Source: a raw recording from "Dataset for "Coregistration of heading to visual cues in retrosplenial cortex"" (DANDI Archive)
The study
The authors image calcium activity in retrosplenial cortex of awake head-fixed mice in a round, air-floated chamber with visual cues on its wall, and ask how this cortex aligns the sense of heading with visual landmarks. The collection covers local excitatory neurons and incoming axons, with heading changed in several ways.

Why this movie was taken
It is one recording with the second of two wall-cue sets, swapped between recordings. A motor turns wall and floor around a female mouse (SKKS091; Slc17a7-Cre, TITL-GCaMP6s). Excitatory neurons express GCaMP6s, brighter when calcium rises with firing. Single two-photon fluorescence panel, 1.63 µm per pixel. The clip covers 0 to 59.6 s (150 frames, 0.4 s apart) of the first rotation block, lit according to the protocol. Heading starts at 62 degrees; full turns back to it end at 17.4, 34.6 and 51.8 s. Cue positions are not recorded. Timing assumes the paper's 10 raw frames/s (the file states about 20). Each frame averages four raw frames, cropped, reduced and lightly smoothed; sideways motion was corrected, but focus shifts and bleaching were not. Contrast is fixed; the picture may be rotated or mirrored.

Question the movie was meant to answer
Does the activity of individual retrosplenial neurons vary with heading relative to the chamber, and if so, is it similar from turn to turn?

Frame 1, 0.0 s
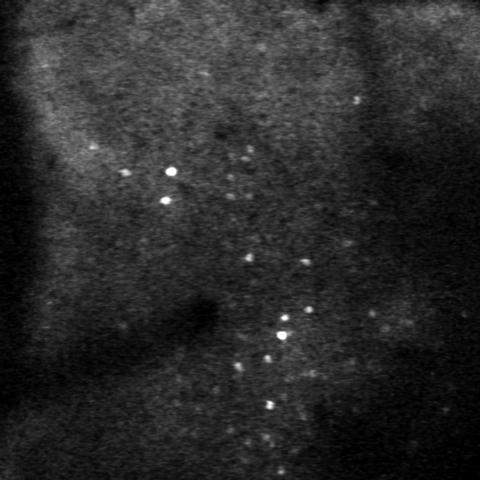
Retrosplenial cortex links an internal sense of heading with what the animal sees. Its excitatory neurons receive visual input and head-direction signals from the anterior thalamus, and other work has found retrosplenial cells that fire over a limited range of headings. Here those neurons carry GCaMP6s, which brightens as spikes let calcium into the cell. Because the head is fixed while wall and floor turn, the cues move past the mouse without normal vestibular input. A cell that follows heading relative to the chamber should therefore brighten at one part of each roughly 17 s turn and do so again on the next. GCaMP6s decays over about a second or more, so at about 21 degrees per second each response will trail its spikes by tens of degrees.

At the starting heading of 62 degrees, activity looks sparse: a scattered minority of compact, probably somatic spots stand out, including two neighbouring bright cells and a looser cluster farther away, while most neurons merge into dim neuropil. The dark oblique band is probably a blood vessel's shadow. One frame cannot separate recent firing from a permanently high baseline, so the bright cells are not yet evidence of tuning; they need to dim and return with heading.

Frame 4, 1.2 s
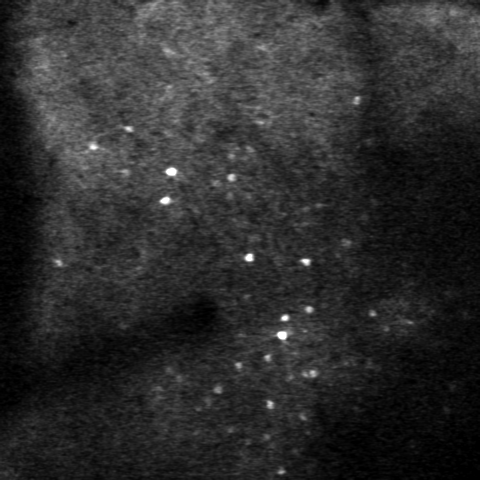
Different excitatory neurons are becoming active while others fall quiet, as expected if each spikes at its own moments rather than all rising together with arousal. Beyond the bright pair, toward the edge of the field, one cell emerges from the neuropil by 0.4 s and strengthens, while a nearby cell fades steadily. That fade fits calcium clearing and GCaMP6s decaying after spikes fired before the clip began. A cell on the other side of the pair jumps in brightness only at 1.2 s, suggesting a fresh burst. In the distant cluster, some cells dim while another brightens. Such opposite changes among neighbours make a uniform focus shift an unlikely cause.

The bright pair barely changes, through sustained firing, slow decay or a high baseline; display saturation could also hide modulation. The chamber has turned only about 25 degrees, so these onsets could reflect heading, a passing cue, the start of motion or spontaneous firing. Recurrence near 17–19 s would favour heading or cue position.

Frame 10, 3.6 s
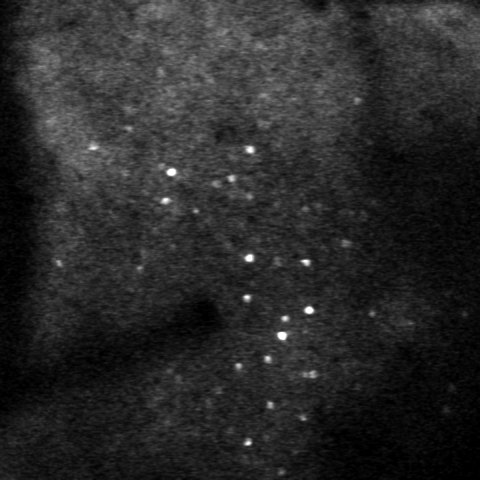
Excitatory neurons now fire one after another rather than together, as expected if each prefers a different heading, though one pass of about 50 degrees cannot separate this from independent spontaneous bursts. A small cell beside the bright pair brightens by 1.6 s, peaks near 2.0 s and then fades partway, a transient that probably reflects a burst followed by calcium clearance. A cell near the blunt end of the vessel shadow builds from about 1.6 s to 2.8 s; it lies below another neuron, midway between pair and cluster, that is already bright by 1.2 s and stays so. A cell beyond the distant cluster switches on abruptly at 2.4 s. A cluster member strengthens from 2.8 s, and a cell on the far side of the pair climbs from about 2.4 s and is still rising at 3.6 s.

Meanwhile the lower cell of the bright pair dims gradually, so its signal was not simply a fixed high baseline, while its partner stays bright. The cell already fading toward the edge nearly returns to neuropil level. If heading or cue position drives these onsets, they should recur in the same order around 19–21 s.

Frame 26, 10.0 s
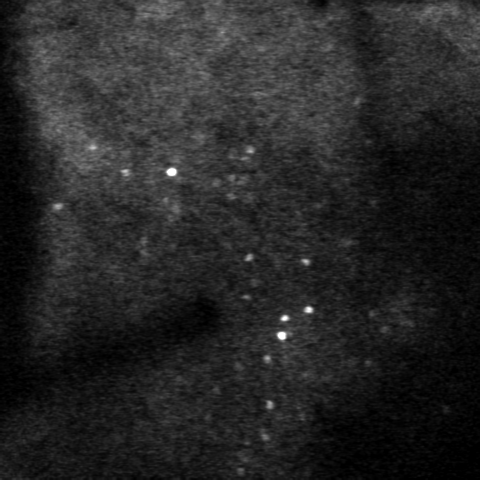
The active set of excitatory neurons turns over as the chamber rotates another 130 degrees or so. The cell climbing at 3.6 s on the far side of the pair is clearly declining by 5.6 s. The cell by the vessel's blunt end and the one beyond the distant cluster also fade, as expected when firing slows and calcium clears. Below the first of these, a neighbour switches on by 4.8 s and wanes by about 8 s. The cell toward the edge brightens at 6.8 s, then drops. By 10.0 s, two other cells on that side have emerged, and one cluster member has strengthened.

The lower cell of the pair nearly disappears by 6.8 s, rebrightens at 8.0 s and fades again. Two episodes within one turn argue against a single narrow heading preference, but could reflect repeated cue features or untuned bursts. Its partner stays bright throughout, so its tuning remains unreadable. More cells dim than brighten, perhaps from falling arousal or some focus drift, but the new onsets make drift alone unlikely. Heading-locked onsets seen now should return around 22–27 s.

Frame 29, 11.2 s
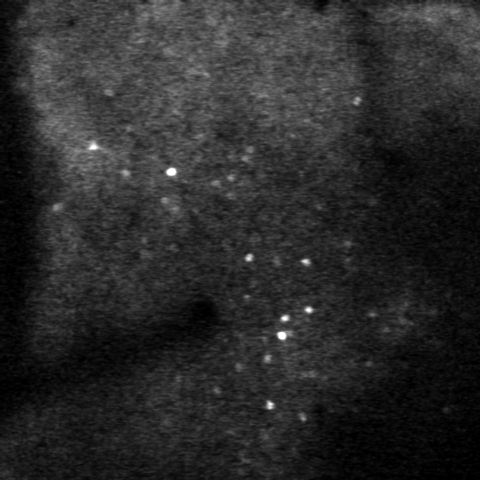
Another small set of excitatory neurons begins firing as the chamber turns about 25 degrees further, while other cells let their calcium fall. Near the edge of the field, a neuron that was faint from 10.0 to 10.8 s brightens sharply by 11.2 s. A rise within one 0.4 s step fits a burst of spikes driving GCaMP6s up quickly. Beside the vertical shadow on the opposite side, a cell climbs more gradually from about 10.8 s, and a weaker one appears below the distant cluster by 11.2 s.

The edge cell's neighbour toward the persistently bright cell dims, as does a neuron in the loose group beyond that bright cell, probably because their firing has slowed. Brightening and dimming side by side make focus drift a poor explanation here. The distant cluster's core barely changes, so sustained firing and high baseline remain indistinguishable. If heading or cue position drives the new onsets, they should return around 28–29 s.

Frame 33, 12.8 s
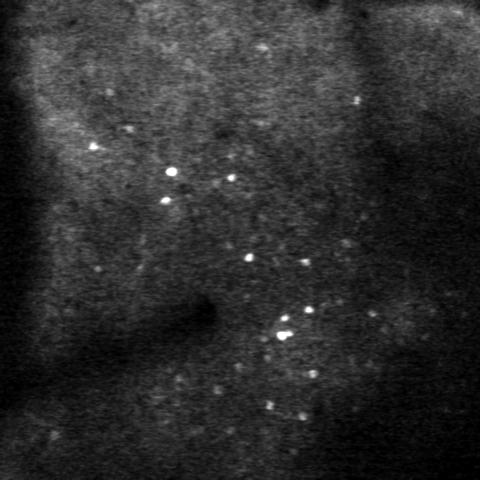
A new group of excitatory neurons starts firing within about a second as the chamber turns about another 33 degrees. In the distant cluster, a cell touching the brightest member appears at 11.6 s and is strong by 12.0 s. The neuron just below the persistently bright cell, the pair's lower member, jumps at 12.0 s and holds, and so does the neuron midway between pair and cluster. On the far side of the pair, another neuron climbs from 12.0 to 12.4 s, and a cell below the cluster rises last. The neuropil brightens by about a tenth over the same second, so a shared increase in input or arousal probably adds to whatever heading or cue drive each cell has.

The lower member's return makes this its third active period within one turn, further weakening a single narrow heading preference. The edge cell that flared at 11.2 s stays bright, suggesting continued spiking, because calcium from one brief burst should be clearing by now. Its fainter neighbours meanwhile fade toward neuropil level. Heading- or cue-locked onsets should recur around 29–30 s.

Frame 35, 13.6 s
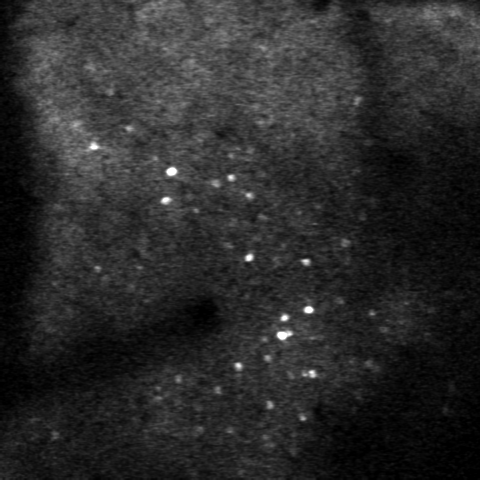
Firing passes to a few more excitatory neurons as the chamber turns about 17 degrees, while some recently active cells let their calcium fall. Between the distant cluster and the vessel shadow, a faint neuron strengthens slightly by 13.2 s and is clearly bright by 13.6 s, as successive spikes would produce. On the far side of the persistently bright pair, another cell emerges from neuropil at 13.2 s and is stronger by 13.6 s. Its neighbour, which climbed at 12.0–12.4 s, begins to dim.

The cell touching the cluster's brightest member fades steadily only a second or so after its peak, fitting a short burst followed by GCaMP6s decay. The cell beside the vertical shadow also fades. By contrast, the pair's lower member stays bright, so it is probably still spiking. This staggered handover could reflect different heading preferences or independent bursts; heading- or cue-locked onsets should return around 30.5–31 s.

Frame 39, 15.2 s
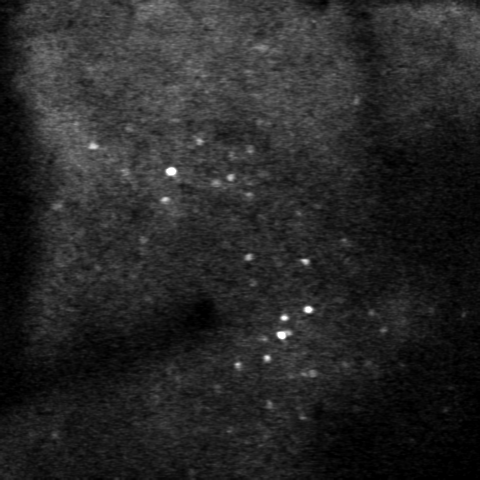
Firing now winds down in many of the recently active excitatory neurons while a few others start, as the chamber turns about 33 degrees further. The pair's lower member dims steadily from 13.6 to 15.2 s, so its third active period is probably ending, with calcium clearing and GCaMP6s decaying. The neuron midway between the pair and the distant cluster also fades, as do the edge cell and several cells below the cluster.

Against this decline, a neuron on the cluster side of the pair emerges at 14.0 s and holds through 15.2 s. Just below the cluster's core, another jumps by 14.0 s and stays bright, although cells around it dim. The neuropil dims too, so a shared fall in input or arousal probably adds to the decline, but it does not easily explain these rises. The pair's upper member and the cluster core barely change. If heading or cue position drives the new onsets, they should return around 31 s.

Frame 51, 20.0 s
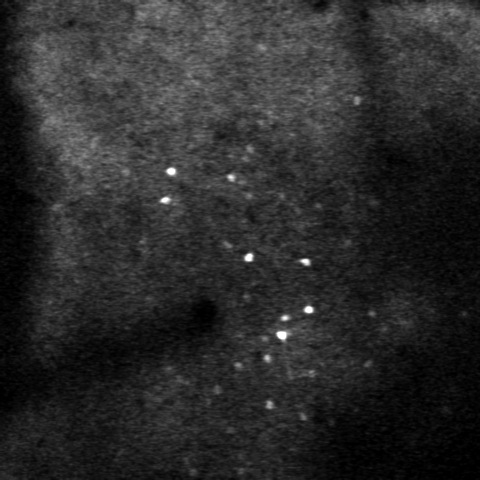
The excitatory population crosses the first full turn at 17.4 s and begins revisiting headings, giving the first chance to look for repeats. The edge neuron and another beyond the pair lose their calcium signal by about 17 s. Two adjacent neurons on the cluster side of the pair brighten by 17.6 s, then wane, while a neighbour that had nearly vanished returns at 18.4 s and strengthens to 20.0 s.

The clearest event is in the neuron midway between pair and cluster. It sinks close to background by 18.0 s, starts to recover at 19.2 s and is intense by 20.0 s, as a strong burst would produce. On turn one it climbed from the first frames and was bright by 1.2 s, which predicts a rise at about 17.4–18.6 s, so this one comes 1–2 s late. Its separate burst at 12.0 s also argues against a single preferred heading.

The pair's lower member rebrightens by 16.0 s, within a second of its 15.2 s low, eases until 18.4 s and is strong at 20.0 s, so its activity still spans many headings.

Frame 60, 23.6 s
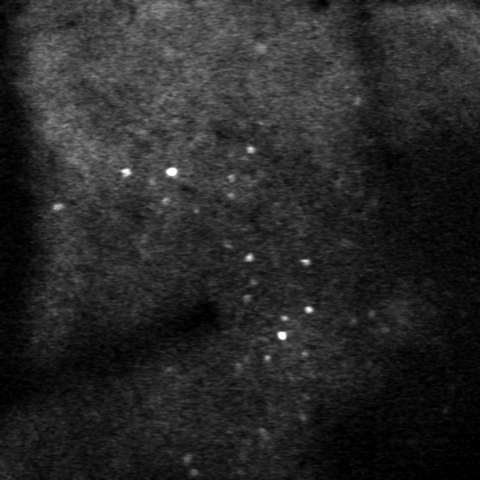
The excitatory population now crosses headings it last passed at about 2.8–6.4 s, and two neighbouring cells repeat well, though one repeat cannot establish tuning. The far-side cell that climbed to 3.6 s on turn one climbs sharply again at 20.8–21.2 s, within about 15 degrees of the same heading. The weaker neighbour that switched on by 4.8 s returns at 20.8–21.6 s, almost exactly on time. The pair's lower member also dims from about 21.6 s to a faint spot by 23.6 s, matching its decline toward 6.8 s. The small cell beside the pair flares at 21.2 s, about two seconds later than before.

Other cells do not match. The vessel-end cell below the midway neuron rises by 20.8 s, more than a second late, as the midway neuron begins to fade. Toward the edge, two neurons strengthen from about 22.4 s, several seconds before their turn-one timing predicts, while the edge cell bright at 6.8 s stays dark.

The pair's upper member also dips slightly near 21.6 s and then intensifies, so its signal is not simply a fixed baseline. If the lower member follows heading or cues, it should rebrighten near 25 s.

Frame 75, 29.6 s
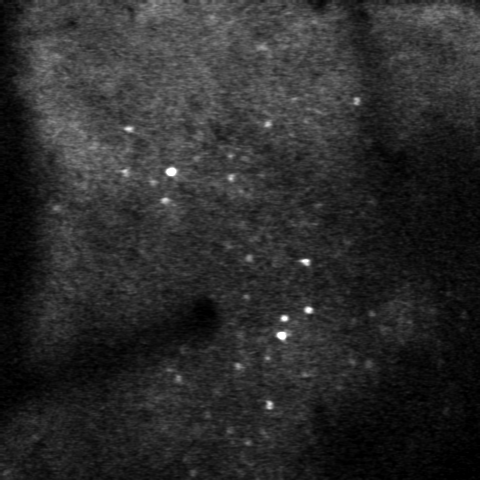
Repetition is mixed as the second turn passes its middle: a few excitatory neurons return on time, others stay silent or fire at new headings. The pair's lower member rebrightens by 24.8 s, as predicted from its rise near 8.0 s, fades to a low near 27.2 s that matches its 10.0 s low, then recovers more gradually from 28.0 to 29.6 s where it had jumped at 12.0 s. Its repeated double peak looks less like random bursting; two cue features could drive it, or a broader, multi-peaked heading response. The cell beside the vertical shadow also brightens from 28.0 to 29.2 s, close to its 10.8–12.8 s rise.

By contrast, the cell touching the cluster's brightest member hardly changes, so its strong 11.6–12.0 s burst does not recur; a different member just above it brightens by 28.8 s. The edge neuron that switches on at 28.4 s is not the one that flared at 11.2 s, which stays dark. The cell beyond the cluster, due near 20 s, fires only at 27.6 s.

Two other edge neurons stay active until about 28.8 s, then fade by 29.6 s. A small cell between them and the pair's upper member flares at 26.4–27.6 s. The upper member stays bright, so its tuning remains unreadable.

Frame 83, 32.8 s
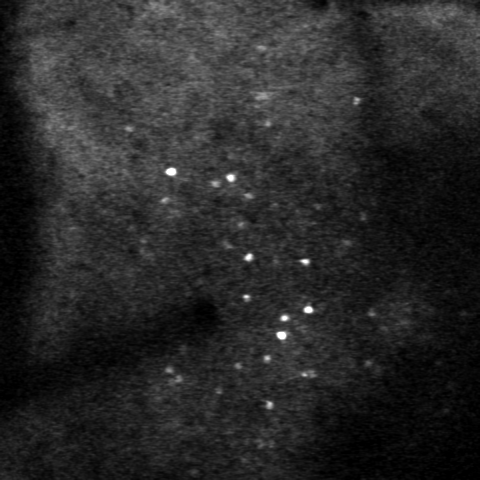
Late in the second turn, a set of excitatory neurons last active around 12–14 s returns together, but mostly one to two seconds late. The midway neuron climbs from 30.8 s and is intense by 31.6 s, as accumulating calcium from repeated spikes would produce; its 12.0 s jump predicted about 29.2 s. A cell below the cluster, one on the far side of the pair and the cell just below the cluster core are late by similar amounts. The neuropil is raised again, as it was then. A common delay of 20–45 degrees across cells could mean a shared internal state or a heading estimate that lags the chamber, rather than independent tuning.

Timing is closer for the pair's lower member, which dims from about 30.8 s to 32.8 s much as it did at 13.6–15.2 s, and for a small cell on the cluster side of the pair that strengthens from 31.2 s. Its brighter neighbour jumps only at 32.4 s. The neuron that emerged at 14.0 s on that side does not reappear. Fading edge cells show that firing is not rising everywhere. These matches cannot separate heading tuning from direct cue responses or shared arousal.

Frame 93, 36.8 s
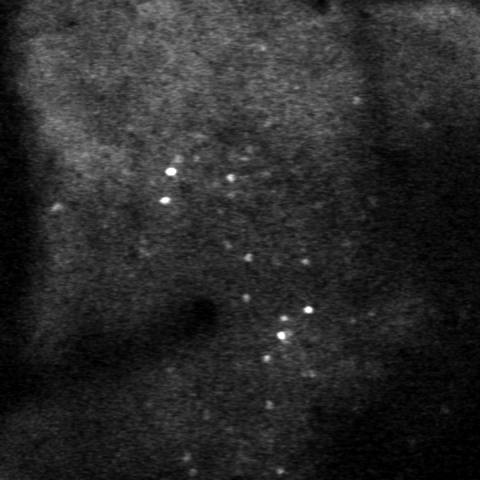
The excitatory population crosses its starting heading again at 34.6 s, and activity passes from the late-turn cells to an early-turn set. The pair's lower member stays faint until about 34.0 s, brightens by 34.8 s and is intense from 35.6 s, as renewed spiking would produce. The same rise came at 15.2–16.0 s on the previous pass, so this one is about 2 s, or 40–45 degrees, late. The response returns over a similar range of headings, but its onset is not tightly locked, perhaps because arousal or ongoing input varies.

A small cell beside the upper member emerges at 36.0–36.8 s; it was silent on both earlier passes, so this is not a repeat of the transient at 1.6–2.0 s, which came from another cell. An edge cell brightens by 35.6 s although it was dark at this heading on turn one. Faint cells also emerge well beyond the cluster.

Meanwhile the midway neuron and several cells below the cluster fade as calcium clears. The midway neuron reaches a low near 36.0 s and lifts only slightly by 36.8 s; the second pass predicts a rise around 36.4–37.2 s, so the next second or so tests that repeat.

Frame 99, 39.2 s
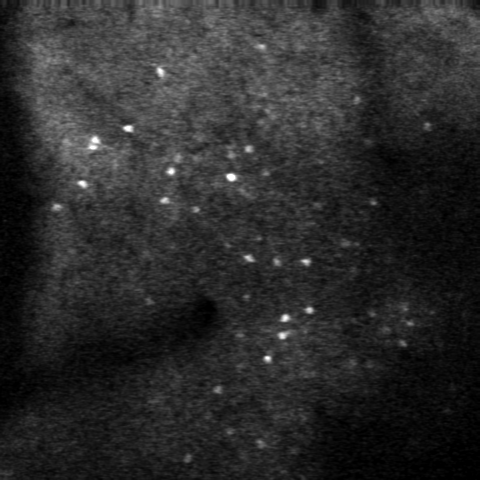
A new group of excitatory neurons takes over near the edge as the chamber turns about 50 degrees. One edge neuron, silent on earlier turns, flares abruptly at 38.0 s and then dims, as after a short burst. Beyond it, three sites light in sequence from 37.6 to 38.8 s and strengthen; one of them also brightened at 20.4–20.8 s and so repeats.

The best-timed repeat is the far-side cell, which climbs to a peak at 38.4 s after rising at 2.8–3.6 s and 20.8–21.2 s, all within about 15 degrees of heading; its response is weaker and briefer this time. The small cell beside the pair also returns, near 38.0 s. The midway neuron rises on schedule but only modestly, well short of its earlier intense burst. On the cluster side of the pair, another neuron jumps at 38.8 s.

From 38.8 s both members of the pair dim together with the normally steady cluster core, and the fine tissue texture changes. That common loss points to a shift of focus, so the pair's dimming cannot be counted as a heading repeat. Movement-related arousal could contribute to the new firing.

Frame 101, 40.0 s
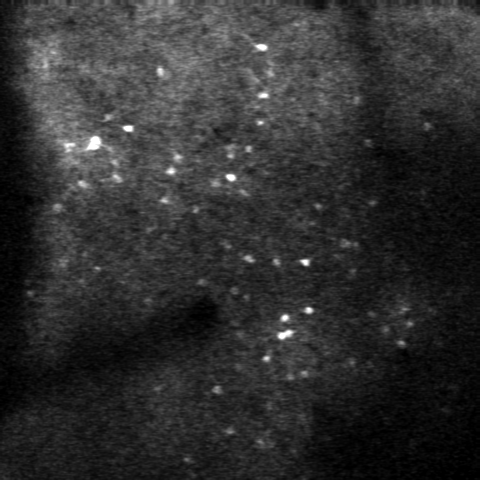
A movement of the brain along the optical axis probably overlies real firing here, so this interval is weak evidence for heading tuning. Much of the distant cluster, both members of the pair and several neurons toward the edge lose signal together at 39.6 s, then partly recover by 40.0 s. Since GCaMP6s decays over a second or more, such a brief shared dip fits a focus shift better than neurons falling silent.

Three neurons spread along a line near the vertical shadow, beyond the bright pair, remain prominent through 40.0 s. One was already faint at 39.2 s; the other two emerge within 0.4 s, through bursts, entry into focus, or both. The cell touching the cluster's brightest member becomes intense by 40.0 s while that member is still dimmed, so it has probably begun a real burst, at a heading far from its 11.6 s one. Toward the edge, two touching cells intensify, and fine processes, probably dendrites, become visible around them; one of the two had been silent on earlier turns, and the processes could mean a changed plane. The neuropil brightens too, so movement-related arousal might contribute. Signals that persist once the tissue settles, and recur near 57 s, would favour heading or cue responses.

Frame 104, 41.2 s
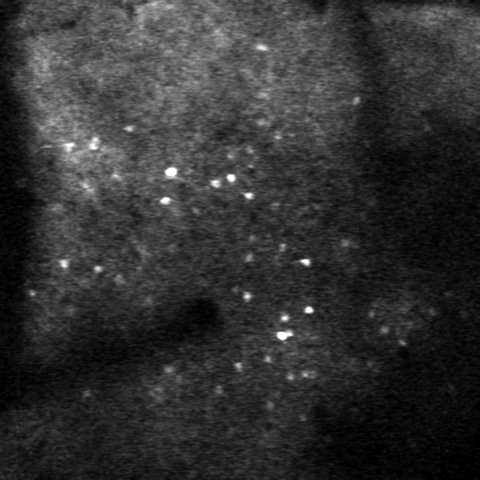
Firing shifts to different excitatory neurons as the chamber turns about 25 degrees, and the staggered onsets point to real activity as well as a settling focus. Both members of the bright pair recover from 40.4 s, together with the cluster core, so their return mainly marks the tissue moving back into plane. The upper one then spreads beyond its earlier size by 41.2 s, which suggests a true rise like its strengthening after the turn-two dip. The lower one is intense at a heading where it was faint on both earlier turns, so that part of its pattern has not recurred. On their cluster side, one neuron builds steadily and a neighbour emerges by 40.8–41.2 s. Another rises near the vessel's blunt end, and two brighten along the edge side. The neuropil is at its brightest in the clip so far, so a shared increase in input or arousal probably supports these rises.

The three aligned neurons and the two touching edge cells fade over about a second, and the processes around the latter become harder to see. Calcium clearance and a return to the earlier imaging plane would both do this, so those cells' responses remain doubtful. The new rises should recur around 57.5–58.5 s if they follow heading or cues.

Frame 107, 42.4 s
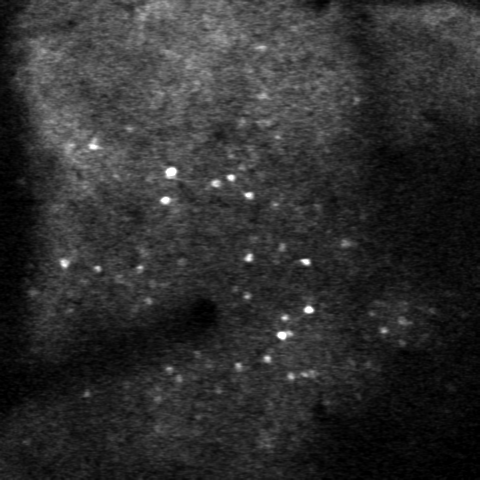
The excitatory neurons are again handing activity from one small group to another as the chamber turns about 25 degrees. Between the pair and the distant cluster, the midway neuron builds steadily from 41.6 s and is bright by 42.4 s, as calcium accumulating over several spikes would produce. The vessel-end cell below it, which had just risen, fades. The midway neuron fires here about 3–4 s after its weak on-schedule rise and 5 s before its next expected one, near 47 s. That further weakens its case for consistent heading tuning.

Another neuron emerges by 42.0 s between two edge cells and the vessel shadow, and one below the cluster core strengthens. The pair's lower member stays bright at 42 s, as it was at the matching 8 and 25 s, but it has skipped the dip that came just before on both earlier turns. Its brightness now may reflect raised activity more than heading.

Several cells toward the edge lose signal gradually, though one of the touching cells partly persists. Calcium clearance fits, but settling focus could contribute.

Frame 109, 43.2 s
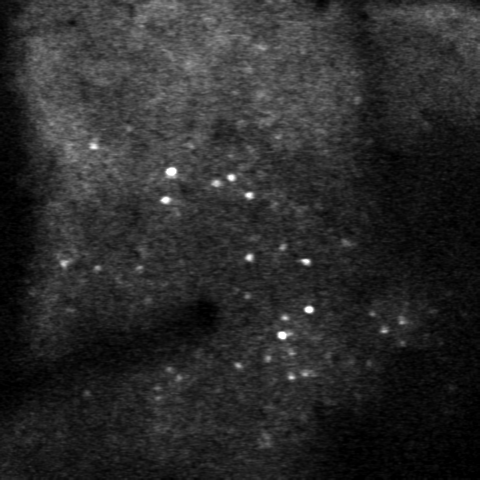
Most of this interval is calcium clearance in neurons that fired earlier, with little new recruitment as the chamber turns about 17 degrees. Two neurons toward the edge dim over 0.8 s, as do the vessel-end cell below the midway neuron and one below the cluster core. The neuropil dims as well. Such gradual losses fit slower firing and GCaMP6s decay as the shared rise of 40–42 s subsides. The vessel-end cell began this episode at about 40.4 s, whereas its turn-one onset near 1.8 s predicts about 36 s, so it does not follow heading closely.

Against this, a faint cell emerges just below the cluster core by 43.2 s, and one well beyond the cluster becomes more distinct from 42.8 s, so a few neurons are probably starting to fire. The midway neuron and both members of the pair hold their signal. The earlier turns predict that the lower member will dim around 44–45 s, so the next second or two will test that repeat.

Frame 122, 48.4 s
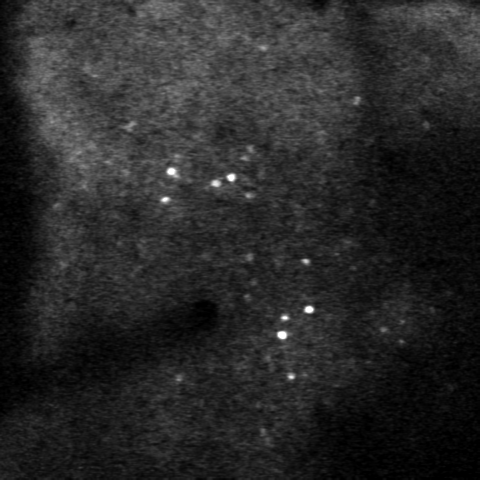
Most of the active excitatory neurons quiet as the chamber turns about 110 degrees, and the third turn repeats the earlier timing only in part. The midway neuron fades through about 45.6 s and stays faint through 48.4 s, so the rise expected near 47 s does not appear, leaving little support for consistent heading tuning. The pair's lower member shows no clear dip around 44–45 s, so its double peak did not recur. It begins to weaken only at 48.4 s, near the time predicted by its turn-two decline.

Edge cells fade early and those well beyond the cluster later, fitting calcium clearance, though a slow focus shift could contribute. Against this, a small cell on the edge side of the upper member flares briefly at 46.8 s, two neighbours on the cluster side strengthen by 47.6 s, and one beside the cluster core returns after 45.6 s. The cell beside the vertical shadow is clearest at 48.4 s, roughly two seconds late. Arousal or shifting input probably loosens these responses.

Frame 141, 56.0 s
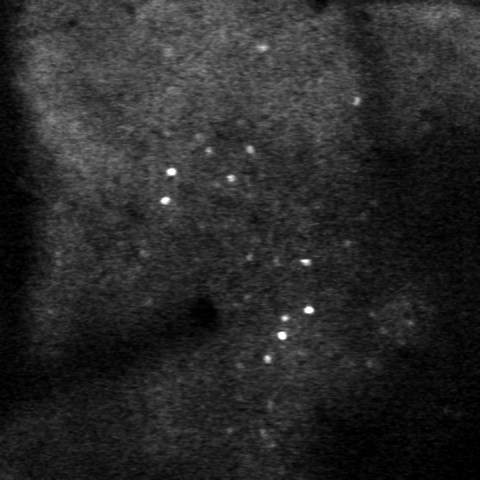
The excitatory neurons quiet near the end of turn three, then a partly different set takes over as the chamber passes its starting heading at 51.8 s. The clearest repeat is the far-side cell above the pair, which rises at 54.0–54.8 s and stays bright, about a second earlier than its 38.0 s onset predicts; it has now responded on four passes within 20–25 degrees of heading. A smaller cell beside it emerges by 54.8 s without an earlier counterpart.

The pair's lower member is faint at 52.0 s, recovers by 53.6 s and is intense by 54.8 s, about a second later than its previous rise predicts, so its activity after the starting heading recurs with a loosely timed onset.

The two neighbours on the cluster side of the pair fade over several seconds, slower than GCaMP6s decay alone, so their firing probably tapers. Just below the cluster core, one neuron goes dark as another appears by 53.6 s and persists. The edge cells that flared at 37.6–40.0 s stay dark, so that activity belonged to one turn. The midway neuron makes only a small rise at 53.2 s, so its strong early-turn burst is again missing.

The cluster core and tissue texture are steady at 52.0 s, so lower shared activity fits the quiet spell better than a focus shift.

